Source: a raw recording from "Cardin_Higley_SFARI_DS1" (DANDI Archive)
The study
MeCP2 regulates gene expression; its loss causes Rett syndrome and its excess MECP2 duplication syndrome. The authors used widefield calcium imaging in awake, head-fixed mice to compare large-scale neocortical activity in control, MeCP2 knock-down and MeCP2 overexpression animals.

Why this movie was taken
It is one of many recordings for that comparison: male mouse 03, CRISPR control group. Dorsal neocortex, both hemispheres from above; orientation may be rotated or mirrored. GCaMP (470 nm excitation) brightens with pooled neural activity; each pixel mixes many cells. Left: fluorescence, fixed contrast. Right: dF/F against each pixel's clip mean, -3.6% (black) to +6.4% (white), smoothed, with dim and noisy pixels damped. The authors corrected for blood flow, but midline and rear-vein changes are likely residual blood signal; mottling is noise. No motion or bleaching correction was added for this clip. It is an unselected excerpt of a longer session: 200 frames, 0 to 59.7 s, three 10 Hz frames averaged into each (0.3 s). Every 4th image line was used, then interpolated. Scale not recorded. No stimulus is listed. Wheel speed (2 s means) is 0 until 20 s, 11-27 cm/s from 20 to 38 s, 0 until 50 s, 7-28 cm/s from 50 to 56 s, 0 until 58 s, then 6 cm/s. The face-movement index is 13-20 before 18 s, 36 at 18-20 s, 22-27 at 20-38 s, 12-16 at 38-50 s, 25-28 at 50-56 s, then 15-18.

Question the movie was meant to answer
Does cortical fluorescence change over the minute, where and when, and is any change related to running or face movement?

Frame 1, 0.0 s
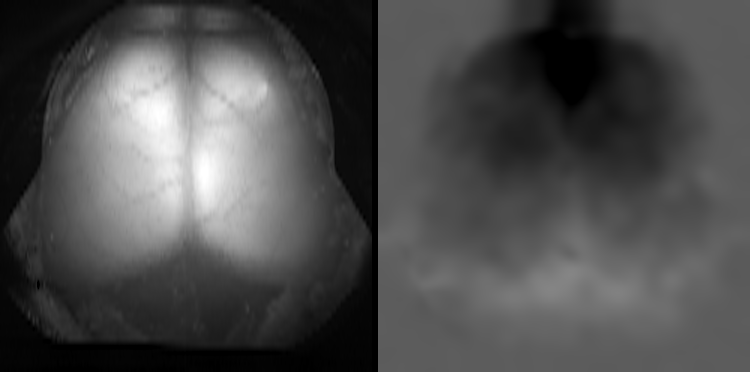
We are looking down on the dorsal neocortex of an awake control mouse. The two hemispheres meet at the midline; the paired tissue beyond one end is probably olfactory bulb, which would put frontal and motor cortex there and visual and retrosplenial cortex toward the opposite, vein-bordered end. When neurons fire, calcium enters and GCaMP brightens, so each pixel pools many cell bodies, dendrites and axons over a fraction of a second. In other work, thalamic input, callosal connections and neuromodulators such as acetylcholine and noradrenaline coordinate this activity across areas, and arousal and running shift it. With no stimulus listed, the recording tests whether cortical activity follows the animal's own behavior, as a reference for cortex with too little or too much MeCP2.

The mouse is now still, with little face movement. Frontal and central cortex sits roughly 2-3% below its own average for the minute, symmetrically, while the rear cortex is only about 0.5% below. That fits a low-arousal baseline, but it means lower than this tissue's average, not silent; slow drift could contribute. The deepest deficit, at the frontal midline, and the raised band at the rear edge lie over large vessels and are probably residual blood signal. Resting brightness mostly reflects indicator expression and optics, not activity.

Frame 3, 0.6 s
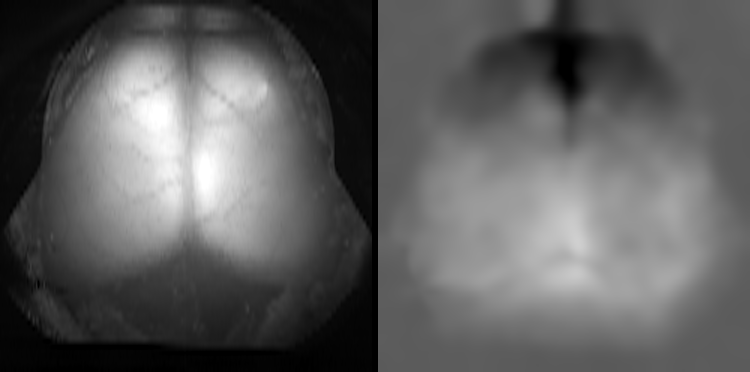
Neurons across both hemispheres become more active together, though the mouse stays still and its face movement low. At 0.3 s central and rear cortex rises only slightly while frontal cortex stays low. By 0.6 s putative visual and retrosplenial cortex stands about 2-3% above average and limb and lateral somatosensory cortex about 1.5%. Frontal cortex gains 1-2% in the same step but started so low that it remains about 1% below its average. The event is therefore cortex-wide, strongest toward the rear, rather than confined there; areas rise within one 0.3 s step, so a travelling wave cannot be separated from a shared rise.

Such a fast, bilateral change fits spontaneous population activity, probably coordinated by callosal and thalamic connections; in other work, resting cortex produces similar events without running. Blood flow usually changes more slowly, though the strongest rise, at the rear midline, may combine retrosplenial activity with vessel signal. A brief twitch or arousal shift could hide within 2 s behavior means. My earlier "low-arousal baseline" was therefore one moment in a fluctuating resting state.

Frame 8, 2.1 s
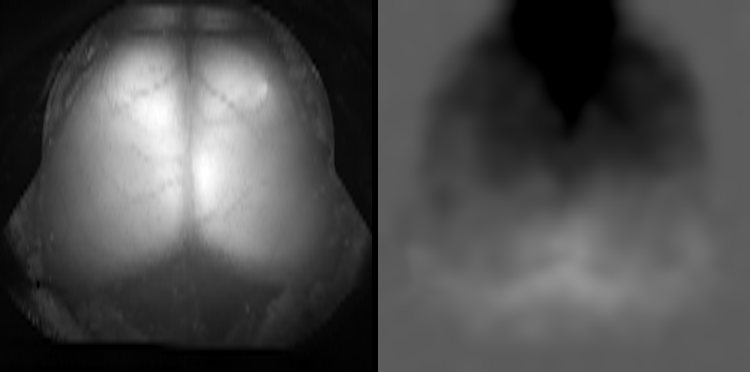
The brief population event subsides, and central and frontal cortex settle back below their own averages while the mouse remains still. By 0.9 s most of the cortex has dimmed. Central, putatively motor and somatosensory areas keep falling to about 2% below average by 2.1 s, and lateral frontal cortex to about 2% and medial frontal cortex to about 3% below. Putative retrosplenial cortex falls steadily from about 3% above to near or just below average. Putative visual cortex alone partly recovers, to 1.5-2% above at 1.5 s, before returning to average at 2.1 s, when only the tissue bordering the rear midline is still about 1% raised.

Synchronous firing probably declined as recurrent excitation waned and inhibition caught up, while calcium clearance and GCaMP's slow unbinding stretched the decay. Visual networks may have received renewed thalamic input. Vessel dilation following activity could also darken tissue on this timescale if blood correction is incomplete. The widening frontal-midline deficit probably includes such vessel signal, so I would not read it as neural silence.

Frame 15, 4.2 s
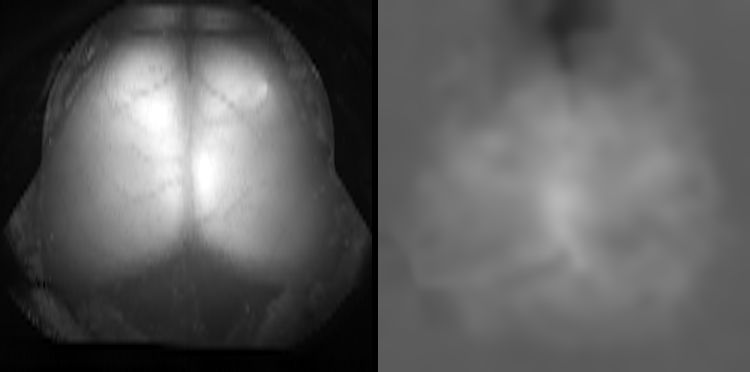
Neurons across much of both hemispheres go through two more population swings while the mouse remains still. By 2.4 s, rear and retrosplenial cortex brightens to about 1-2% above average, central cortex to just above its own, and the frontal deficit shrinks to about 1%; this event fades, and by 3.6 s nearly the whole dorsal cortex is about 1-2% below average. Activity then returns within 0.6 s, first over central and rear cortex, with a small lateral patch stronger in one hemisphere. By 4.2 s it includes putative motor cortex and is strongest, near 3%, along the central midline.

Cortical and thalamic networks probably alternate between shared excitation and reduced firing, with callosal axons helping keep the hemispheres together. The speed favors neural activity, although the midline peak may include vessel signal. The rear-midline venous region turns far darker than nearby cortex at 3.6 s, strengthening the case for blood contamination there. Frontal cortex gains about 1.5% at 4.2 s, as much as in the first event, but now from a higher starting level, so it ends just above average.

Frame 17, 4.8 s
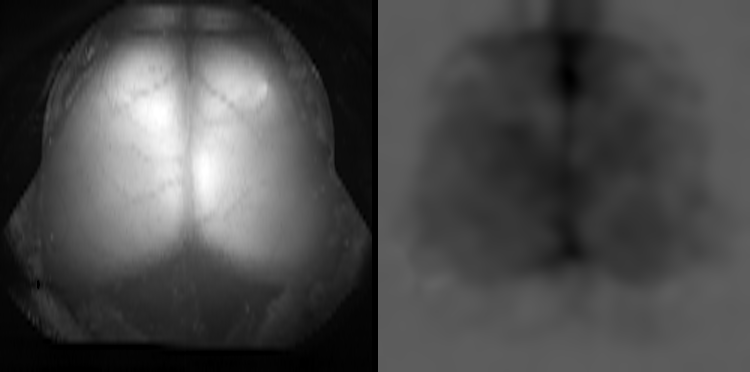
Neurons across nearly the whole dorsal cortex drop out of the shared active state together within 0.6 s, while the mouse remains still. By 4.5 s every area has lost about 1-2%: most are back near their own averages and frontal cortex about 0.7% below, while medial cortex flanking the midline, putatively retrosplenial and medial motor, stays slightly raised because it started highest. By 4.8 s those areas have fallen too, and both hemispheres lie about 1-2% below average. The fall is largest medially, nearly 5% over retrosplenial cortex, and smallest laterally, about 2%, with no clear order between areas.

Recurrent excitation probably collapsed across areas together, through inhibition or a loss of shared thalamic drive, and calcium was then cleared. This low resembles the one at 3.6 s, so the resting cortex seems to swing repeatedly within about a second, without any running.

The midline itself goes from brightest to darkest, and at 4.5 s it is already dimmer than the cortex beside it. That suggests vessel signal exaggerated the earlier central-midline peak, and it may also contribute to the widespread fall.

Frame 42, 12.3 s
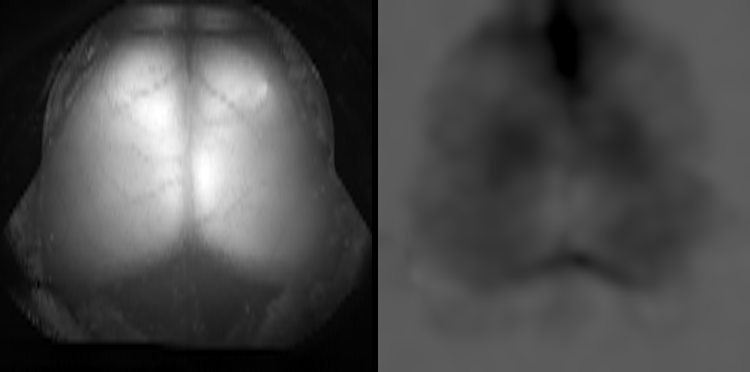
Resting cortex keeps swinging while the mouse stays still, with two clear rises between longer lows. After a deeper low at 5.1 s, 1-3% below average, neurons in medial rear cortex, probably retrosplenial, lead a rise: a compact midline patch reaches about 2% above average at 6.3 s while most other areas sit near or just below theirs. From 6.6 to 9.9 s most cortex is about 1-2% low, broken by a partial recovery near 8 s. At 10.2-10.5 s both hemispheres brighten within 0.3 s, putative limb sensorimotor areas climbing from 2% below to nearly 1% above average; frontal cortex only approaches its own. The rise decays by 11.1 s, later in one hemisphere's visual cortex.

By 12.3 s paired limb areas are among the lowest tissue, near 2% below average, while retrosplenial cortex recovers to about 0.5% below. Limb areas may receive little movement-related input now, but average includes later running. At 6.3 s the rear vein is darker than the retrosplenial patch in front of it, so vein signal spreading into that tissue is unlikely to explain the rise, though local blood effects remain possible.

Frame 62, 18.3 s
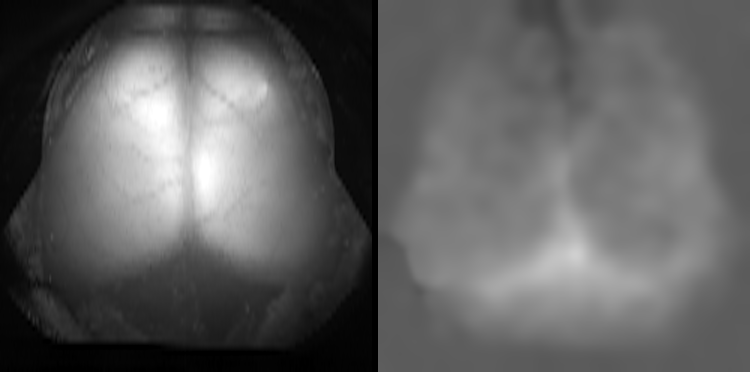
The cortex shifts from local retrosplenial activity to a hemisphere-wide rise as the face becomes active, while the wheel stays still. At 13.2 s putative retrosplenial neurons brighten bilaterally to about 1% above average while limb sensorimotor areas remain low. The rear vein stays darker than this tissue, again favoring a neural source. Activity falls by 14.4 s, partly recovers at 15.3 s, mainly toward the rear, and is again medial at 16.2 s.

At 17.4 s nearly all dorsal cortex drops to about 1-3% below average; by 18.3 s rear and lateral cortex is about 1.5% above, limb areas about 1% and frontal areas about 0.5%. This coincides with the peak face-movement bin (18-20 s), before running. Noradrenaline and acetylcholine, whose cortical axons in other work become active with whisker movement and before walking (PMC10238096), with facial feedback and motor signals through thalamus, probably recruit neurons broadly, but the 2 s bins cannot show which came first. The rear-midline extremes, and brightening beyond the cortical edge, suggest blood signal exaggerates this swing.

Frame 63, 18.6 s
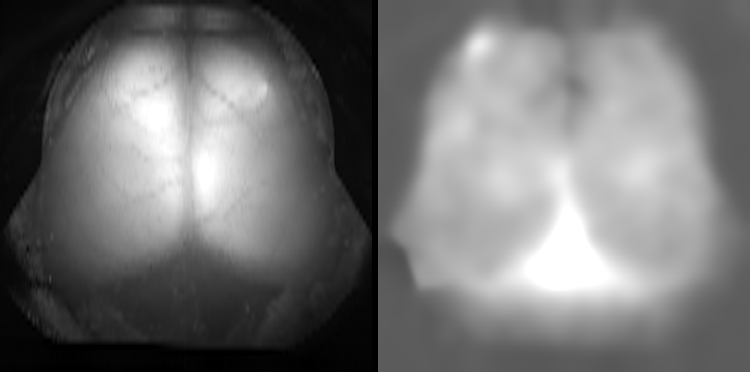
Neurons across nearly the whole dorsal cortex join a stronger active state within 0.3 s, while the wheel is still at rest and face movement is in its highest bin. Both hemispheres climb from about 0.5-2% to 3-4.5% above average, frontal cortex included. Paired patches in central cortex, near the putative limb sensorimotor areas that were lowest at 12.3 s, now reach about 5%, standing out from the putative visual cortex behind them.

This pattern fits arousal-linked noradrenaline and acetylcholine raising excitability broadly, with movement-related and somatosensory input adding a local peak. The mouse may be shifting its limbs or posture before running, but the wheel cannot show that, and whisker or face input is also possible.

The saturated wedge at the rear midline lies over the large veins, so residual blood signal probably inflates it and perhaps some of the broad rise; the cortical landmarks shift far too little for sideways tissue movement to do so. The paired patches are harder to explain that way. The one-sided frontal-edge spot is less certain.

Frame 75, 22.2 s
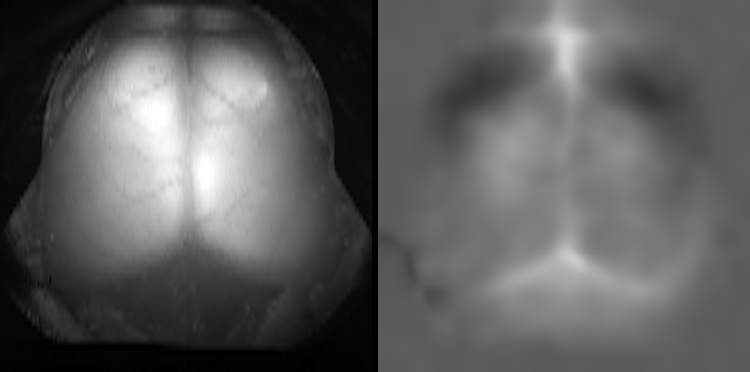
Around running onset the most active populations shift from central to frontal-lateral cortex and back. At 18.9 s, before measured running, putative limb sensorimotor areas pass 6% above average, their highest of the surge. At 19.2 s paired frontal-lateral patches, putatively motor and perhaps face or mouth sensorimotor, peak near 6% as rear cortex already fades. Limb areas drop to about 3% by 19.5 s while the frontal-lateral band holds 4-5% to 20.4 s, within the first running bin. By 21.0 s limb and retrosplenial areas are back above 4% as frontal-lateral cortex falls. By 22.2 s frontal crescents lie about 1.3% below average, limb areas about 2% above.

Arousal with limb or postural input probably drives the first peak, facial or motor signals the frontal phase, and stepping feedback through thalamus the second limb peak. Frontal firing may drop once movement starts, but the low barely passes pre-run rest (about 1% below); incompletely corrected vessel dilation would also darken it. The rear-midline wedge stays saturated to 21.9 s; in other work midline veins lose hemoglobin at locomotion onset (PMC11931294), which would brighten them.

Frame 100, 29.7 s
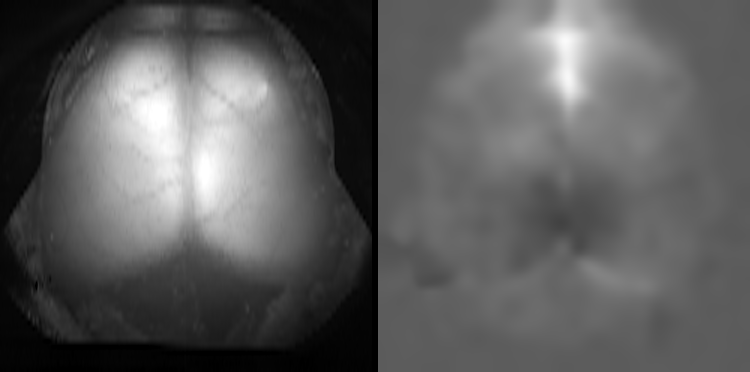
While the mouse keeps running, putative limb sensorimotor areas stay modestly active in both hemispheres, but the cortex-wide surge around running onset is not sustained. These paired areas hold about 1-2% above average at most moments through 29.7 s, about 3% above their resting level, consistent with limb commands and stepping feedback through thalamus. Brief pulses at 23.7, 27.0 and 29.1 s lift much of the cortex, limb areas to about 3% in the first. Frontal-lateral cortex recovers from its deficit to near average by about 24 s and to 1% above by 29.4 s. Because running continues, that dip was transient, which argues against lasting frontal suppression and suits either rebalanced firing or a passing blood effect.

Medial rear cortex, putatively retrosplenial, drops at 24.3 s to about 1-1.5% below average, stays there to 26.7 s, then rises and falls with each pulse. The rear-midline vein swings much further at the same moments, so blood signal probably dominates. By 29.7 s, paired tissue beside the midline is about 0.5-1% low while the vein is not, making reduced retrosplenial firing more plausible. The bright frontal midline and one-sided rear-edge darkening are probably not neural.

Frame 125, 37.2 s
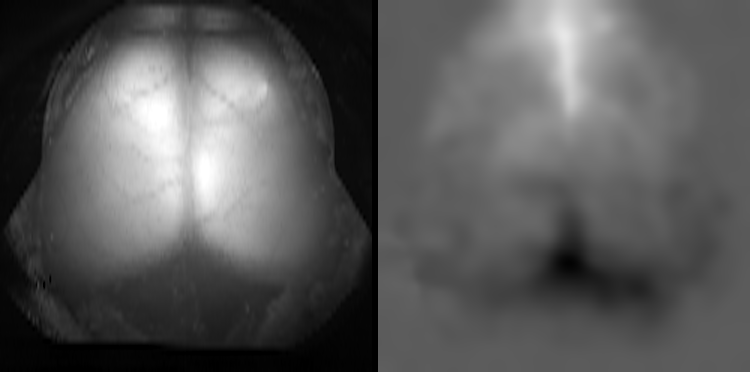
Neurons in putative limb sensorimotor areas, and now equally in frontal cortex, stay modestly active in both hemispheres as running continues, while medial rear cortex fluctuates more. At 30.9 s nearly all dorsal cortex is about 1-2% above average. Rear cortex drops below average at 31.8 s, rejoins a broad rise of 1-2% from 32.1 to 33.0 s, and settles near average from 33.9 s, while limb and frontal areas hold 1-2%, consistent with ongoing limb commands, premotor drive and stepping feedback. These rises are far weaker than the surge around running onset, so steady running apparently does not hold the whole cortex in that state.

At 36.0 s tissue on both sides of the rear midline falls about 1% below average, just behind the still-raised limb areas. By 37.2 s much of it recovers, although the vein darkens further. That separation leaves room for a brief drop in retrosplenial firing, but the darkest point at 36.0 s is on the midline, and most rear dips follow the vein, so changes in vessel diameter could explain them. The swing from saturated wedge to dark, lopsided rear edge is probably blood, since the brightening spills beyond the cortex.

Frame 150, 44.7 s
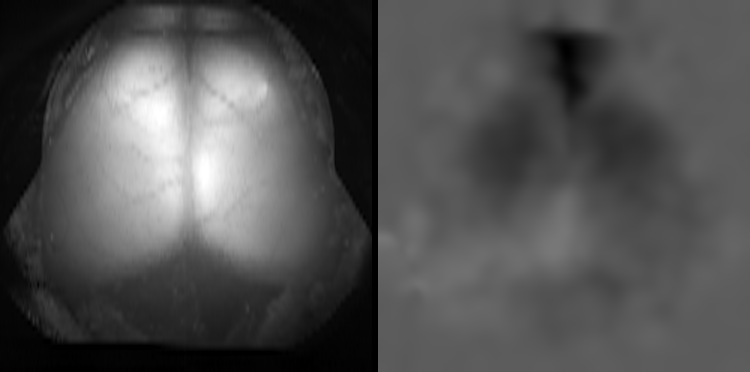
Neurons in putative limb sensorimotor areas lose their running-related activity as the mouse stops. Medial rear cortex falls first, to about 2.5% below average at 37.8 s in the last running bin, but the adjoining vein is then saturated dark. Limb areas cross their average near 38 s and reach 1% below by 38.4 s, just after the wheel reads zero, while frontal cortex stays about 1% above and falls below only by 39.6 s. The paired limb areas reach about 2-2.5% below average from 39.6 to 41.7 s and remain the lowest cortical tissue at about 1.5-2% below through 44.7 s, whereas rear cortex climbs to within about 1% of average by 42.3 s and medial rear cortex, putatively retrosplenial, reaches its own by 44.7 s.

Limb commands, stepping feedback and arousal probably all decline, and calcium clearance then lowers the signal; the lasting limb deficit outlives GCaMP decay, so it suggests reduced input. The return of the 12.3 s pattern after running strengthens its link to stillness and makes simple drift less likely. Slow vascular recovery may contribute, especially near the rear midline, where a 1% peak at 44.7 s adjoins the vein. The frontal midline's reversal from bright to dark is probably vascular.

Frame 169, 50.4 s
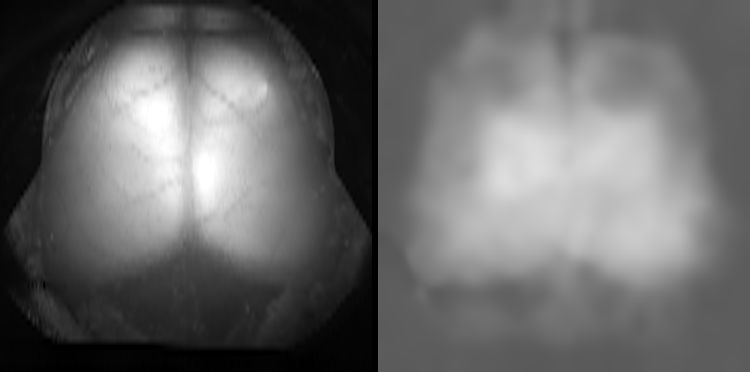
Neurons across both hemispheres switch from the resting pattern into a strong shared active state as the mouse starts its second run. Through 48.6 s, putative limb sensorimotor areas stay about 1.5-2% below average while medial rear cortex fluctuates, extending the link with stillness. Rear cortex then moves first: by 49.5 s, before measured running, putative visual and retrosplenial areas are about 1% above average and limb areas only at theirs; at 49.8 s rear cortex reaches 1-2%, one hemisphere ahead, while frontal cortex is still nearly 1% below. The change therefore probably begins with arousal or preparation. By 50.4 s, in the first running bin, limb areas reach about 5% and rear cortex about 4%, while frontal patches rise only 1-2%.

Noradrenaline and acetylcholine probably raise excitability broadly, with limb commands and stepping feedback strengthening the central peak. The rise is fast, peaks in the limb areas and largely stops at the rear cortical border, and at 49.8 s the vein has not brightened, so neural activity is its likeliest source. Limb areas rose strongly at the first onset too, but the frontal-lateral phase that followed there has no counterpart so far.

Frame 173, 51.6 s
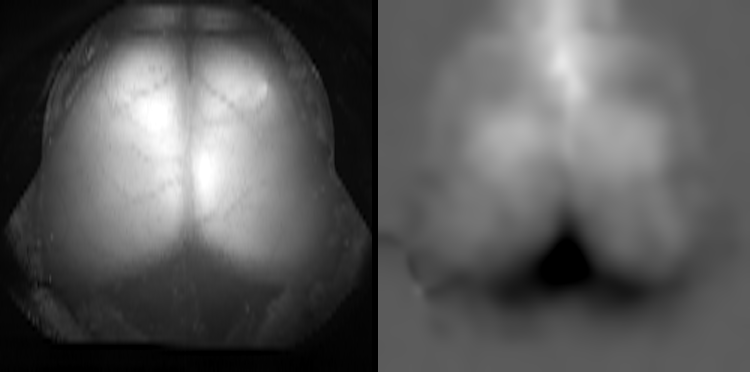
Neurons across both hemispheres leave the run-onset surge within about a second, but putative limb sensorimotor areas stay most active as the mouse runs. The surge peaks at 50.7 s, with these paired areas at about 5%. By 51.6 s they still hold about 3%, whereas putative visual cortex has fallen from about 4% to 0.5-1% and lateral frontal cortex lies about 1% above average. In other work noradrenergic axons respond briefly to movement and cholinergic axons for longer (PMC10238096), so noradrenaline may shape the brief, broad rise, with inhibition and adaptation helping end it; limb commands and stepping feedback through thalamus could sustain the center. As in the first run, onset recruits cortex more widely than continued running.

Rear-midline tissue flips from very bright to saturated dark within 0.9 s, and the darkening spreads along the rear veins and past the cortical border while the frontal midline stays bright. At the first onset this wedge was bright, so it probably reflects blood and may exaggerate the medial rear fall. The lateral visual decline is farther away and may be partly neural, but it runs in step with the wedge.

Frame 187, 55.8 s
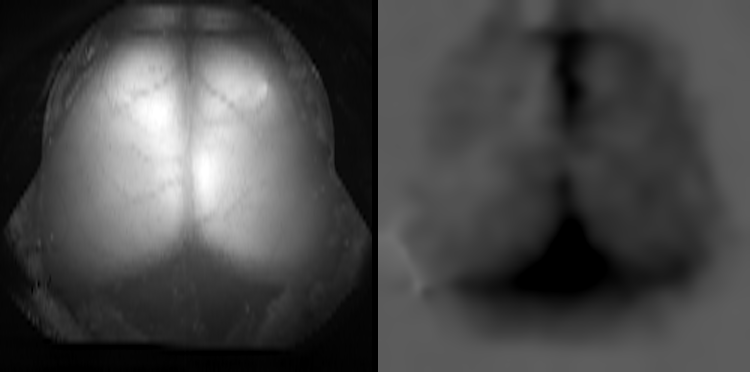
Neurons in putative limb sensorimotor areas keep their running-related activity for about two more seconds, then lose it in both hemispheres as the wheel slows. These areas hold about 2-3% above average through 54.0 s, fall to about 1.7% at 54.3 s and to average by 54.6 s, dip to about 1% below at 54.9 s, return briefly to average, and fall again by 55.8 s. Mean wheel speed drops from 28 cm/s at 52-54 s to 7 cm/s at 54-56 s, so weaker limb commands and stepping feedback are the likeliest cause; 2 s means cannot show whether the mouse had stopped. One hemisphere falls first at 54.6-54.9 s, the other is lower at 55.8 s, so the two sides separate briefly.

Frontal-lateral areas ease from about 1% to 0.3% above average at 52.2 s without a clear dip like that of the first run.

Retrosplenial cortex rises to 4-4.5% and visual cortex to about 2.3% at 53.1 s as the rear-midline wedge saturates bright; the wedge is saturated dark by 55.8 s. Because that swing crosses the cortical border, blood probably exaggerates both changes.

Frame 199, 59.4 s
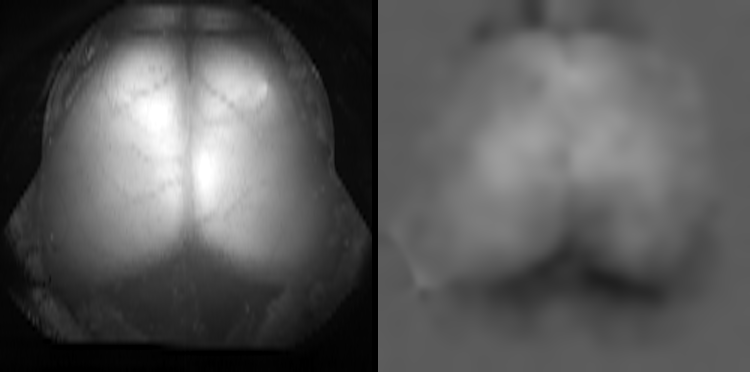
Neurons across both hemispheres fall into a deep low as the mouse stops, then rejoin a shared active state as the wheel moves again. By 57.0 s nearly all dorsal cortex is below average, with putative limb sensorimotor areas among the lowest at about 3%. Paired frontal patches recover to about 0.5% below average by 58.2 s while the rest stays 2-3% low. Limb commands, stepping feedback and arousal probably decline, though vessel dilation after the run could deepen this low.

By 58.8 s most cortex has partly recovered, rear cortex most and limb areas least; at 59.1 s putative visual cortex stands about 1% above average, ahead of limb and frontal areas, as in the second onset. By 59.4 s limb areas reach about 2-2.5% above average and rear cortex about 0.5-1%. This rise falls in the slow-running bin, with little face movement, so renewed limb input plus modest arousal is plausible. A third movement-related rise strengthens the behavioral link, though its order relative to stepping is unresolved.

The frontal midline flips from saturated dark to bright within 0.6 s. The cortical landmarks barely shift, so a rapid change in the blood signal remains the likeliest reading, although movement along the viewing axis is not excluded.

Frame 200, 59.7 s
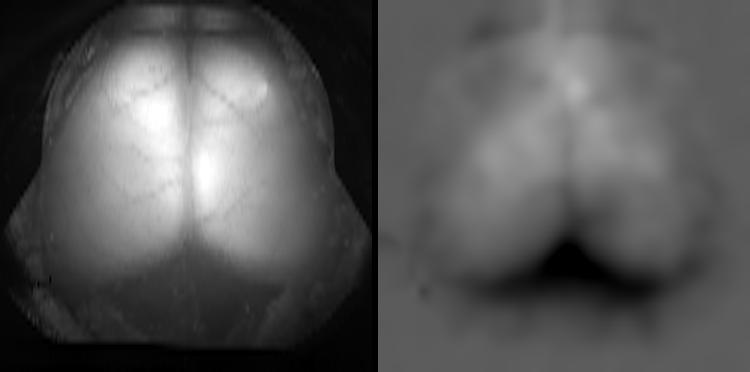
Neurons in putative limb sensorimotor areas stay active in both hemispheres as the mouse moves slowly, while the rest of the brief shared rise already weakens. The limb areas still hold about 2% above average, whereas frontal-lateral patches slip from about 0.7% to 0.3% above and rear cortex drops to between average and 0.5%; medial frontal cortex, beside the bright midline, stays near 1.3%. Ongoing limb commands and stepping feedback probably sustain the center as the arousal-related component fades, but a single 0.3 s step is close to the usual flicker, and the recording ends before this can be tested.

The rear midline plunges to saturated dark along the veins while the frontal midline brightens, as at 51.6 s. This opposing, border-crossing change suggests blood signal, and probably exaggerates the medial rear dimming.

Over the minute, cortical activity fluctuates at rest, surges broadly around movement onset, and follows running best in limb areas and the medial frontal cortex in front of them, the latter less certainly because of the frontal vessels; one control clip cannot establish cause.

